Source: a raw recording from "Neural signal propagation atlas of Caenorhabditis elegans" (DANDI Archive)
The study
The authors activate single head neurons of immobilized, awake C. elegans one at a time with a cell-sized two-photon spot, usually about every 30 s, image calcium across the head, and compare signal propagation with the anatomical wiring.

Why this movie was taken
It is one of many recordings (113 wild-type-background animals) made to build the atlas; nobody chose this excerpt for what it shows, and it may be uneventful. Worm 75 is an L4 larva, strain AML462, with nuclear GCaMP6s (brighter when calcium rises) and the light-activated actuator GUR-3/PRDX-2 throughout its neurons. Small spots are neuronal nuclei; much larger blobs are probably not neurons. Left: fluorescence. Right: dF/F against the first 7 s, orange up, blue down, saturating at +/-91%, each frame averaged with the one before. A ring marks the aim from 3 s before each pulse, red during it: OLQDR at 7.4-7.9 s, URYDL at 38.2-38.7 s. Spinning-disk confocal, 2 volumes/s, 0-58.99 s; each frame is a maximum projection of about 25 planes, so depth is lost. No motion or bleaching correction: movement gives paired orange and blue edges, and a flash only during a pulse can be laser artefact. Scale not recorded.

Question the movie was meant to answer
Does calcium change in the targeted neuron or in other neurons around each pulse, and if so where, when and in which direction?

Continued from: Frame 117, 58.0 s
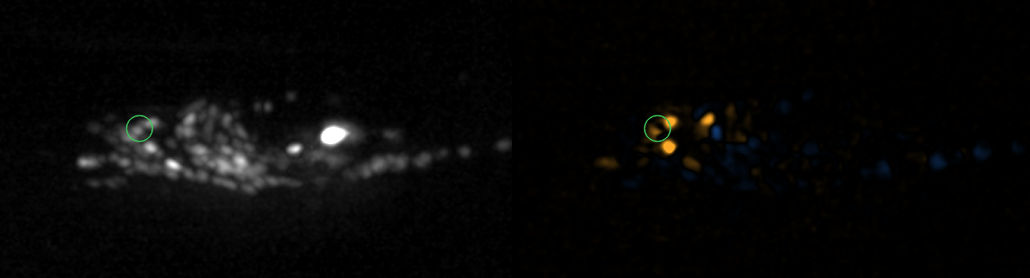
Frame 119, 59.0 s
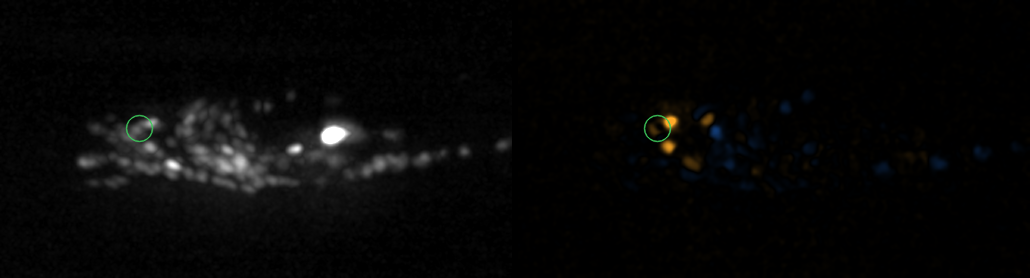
URYDL's rise weakens by half or more in the last two volumes, but it falls with other cells: the nearer neighbour and the nucleus just behind OLQDR dim sharply, and the nucleus nearer the nose returns toward baseline. This is the shared flicker seen throughout, and nuclear GCaMP6s would not usually decay so fast. Allowing for it, URYDL is still raised, by about 20% at its centre and more on its nose side, so the late climb is reduced rather than cancelled. OLQDR holds its strong rise, about three times its baseline fluorescence.

The excerpt ends with a likely response in one target and an ambiguous one in the other. OLQDR rose from its pulse onward and never returned to baseline, which fits GUR-3/PRDX-2 drive, although a single pulse cannot rule out spontaneous activity. URYDL dimmed for about 9 s after its pulse, then climbed slowly. The neighbours that began to rise one to three seconds after OLQDR are candidate followers, and the nucleus behind it that lost about 60% of its fluorescence is a candidate for falling calcium; neither is established. Motion-corrected traces and repeated stimulation would be needed to test them.

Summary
C. elegans head neurons mostly use graded potentials: depolarization admits calcium, and synapses, gap junctions or neuropeptides can pass the signal on. Here, light on GUR-3/PRDX-2 should depolarize OLQDR and then URYDL, with nuclear GCaMP6s reporting calcium after a lag. OLQDR flashed during its pulse (7.5-8.0 s), mostly laser-excited fluorescence, but kept a rise of about a third from 8.5 s, larger than any other measured nucleus showed just after the pulse. It then climbed steadily, to about double its baseline fluorescence by 25 s, two and a half times by 32 s and about three times from 45 s to the end. Two nuclei beside it and one just behind began to rise about one to three seconds after it, and a compact nucleus farther back fell steadily to about 60% below baseline. URYDL flashed at 38.5 s, then sat about 20% below baseline from 39.5 to about 46 s, crossed baseline near 48 s and rose to about 45% by 58 s. A fast flicker shared by distant nuclei ran through the whole excerpt, from before the first pulse. It reflects small changes in depth or in how the planes sample the nuclei, and it rides on these slower trends without explaining them.

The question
Calcium probably changes in the first target. OLQDR's rise starts with its pulse, outlasts the laser and grows in place for more than 40 s; neurons targeted in most of the other recordings compared show similar slow ramps. One pulse after a seven-second baseline cannot exclude spontaneous activity. URYDL shows no early rise: it dims after its pulse, more than any other nucleus, and rises only about 10 s later, so bleaching, a calcium fall and a slow response remain open. Elsewhere, the nuclei near OLQDR rise from about 9-11 s (upward), a ventral cord nucleus brightens briefly at 8.0-10.5 s, and the compact nucleus behind OLQDR dims gradually through the movie (downward). The first two are candidate followers of OLQDR. The downward change, and smaller falls in several ventral cord nuclei, are real dimming beyond uniform bleaching but have no pulse-locked onset. No connection is proven.

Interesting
1. A half-second pulse is followed by about 50 s of raised signal in OLQDR. In I2 neurons the GUR-3 light response needs PRDX-2, and redox signalling has been proposed to carry it [PMC9521893], so slow signalling downstream of the receptor is possible, as is a lasting depolarized state or recurrent input. I am fairly confident the rise is sustained and dates from the pulse, less sure of its cause. Repeated and sham pulses, and animals lacking the actuator, would test it.

2. OLQDR's neighbours rise soon after it and stay up. OLQ neurons are linked by gap junctions to the hub neuron RIH, which also couples to FLP, CEP and ADF neurons and can stay active for up to 25 s after nose touch [PMC3145979], so excitation could spread this way; whether these neighbours belong to that network is unknown. Confidence is low to moderate. Identifying them, then repeating the stimulation in *unc-13*, *unc-31* or innexin mutants, would separate the routes.

3. URYDL dims before it rises. Bleaching followed by a slow calcium rise, or a real early fall, would both fit. Confidence in the sequence is moderate, in its meaning low. A calcium-insensitive nuclear reference imaged alongside would show whether the early loss is bleaching.

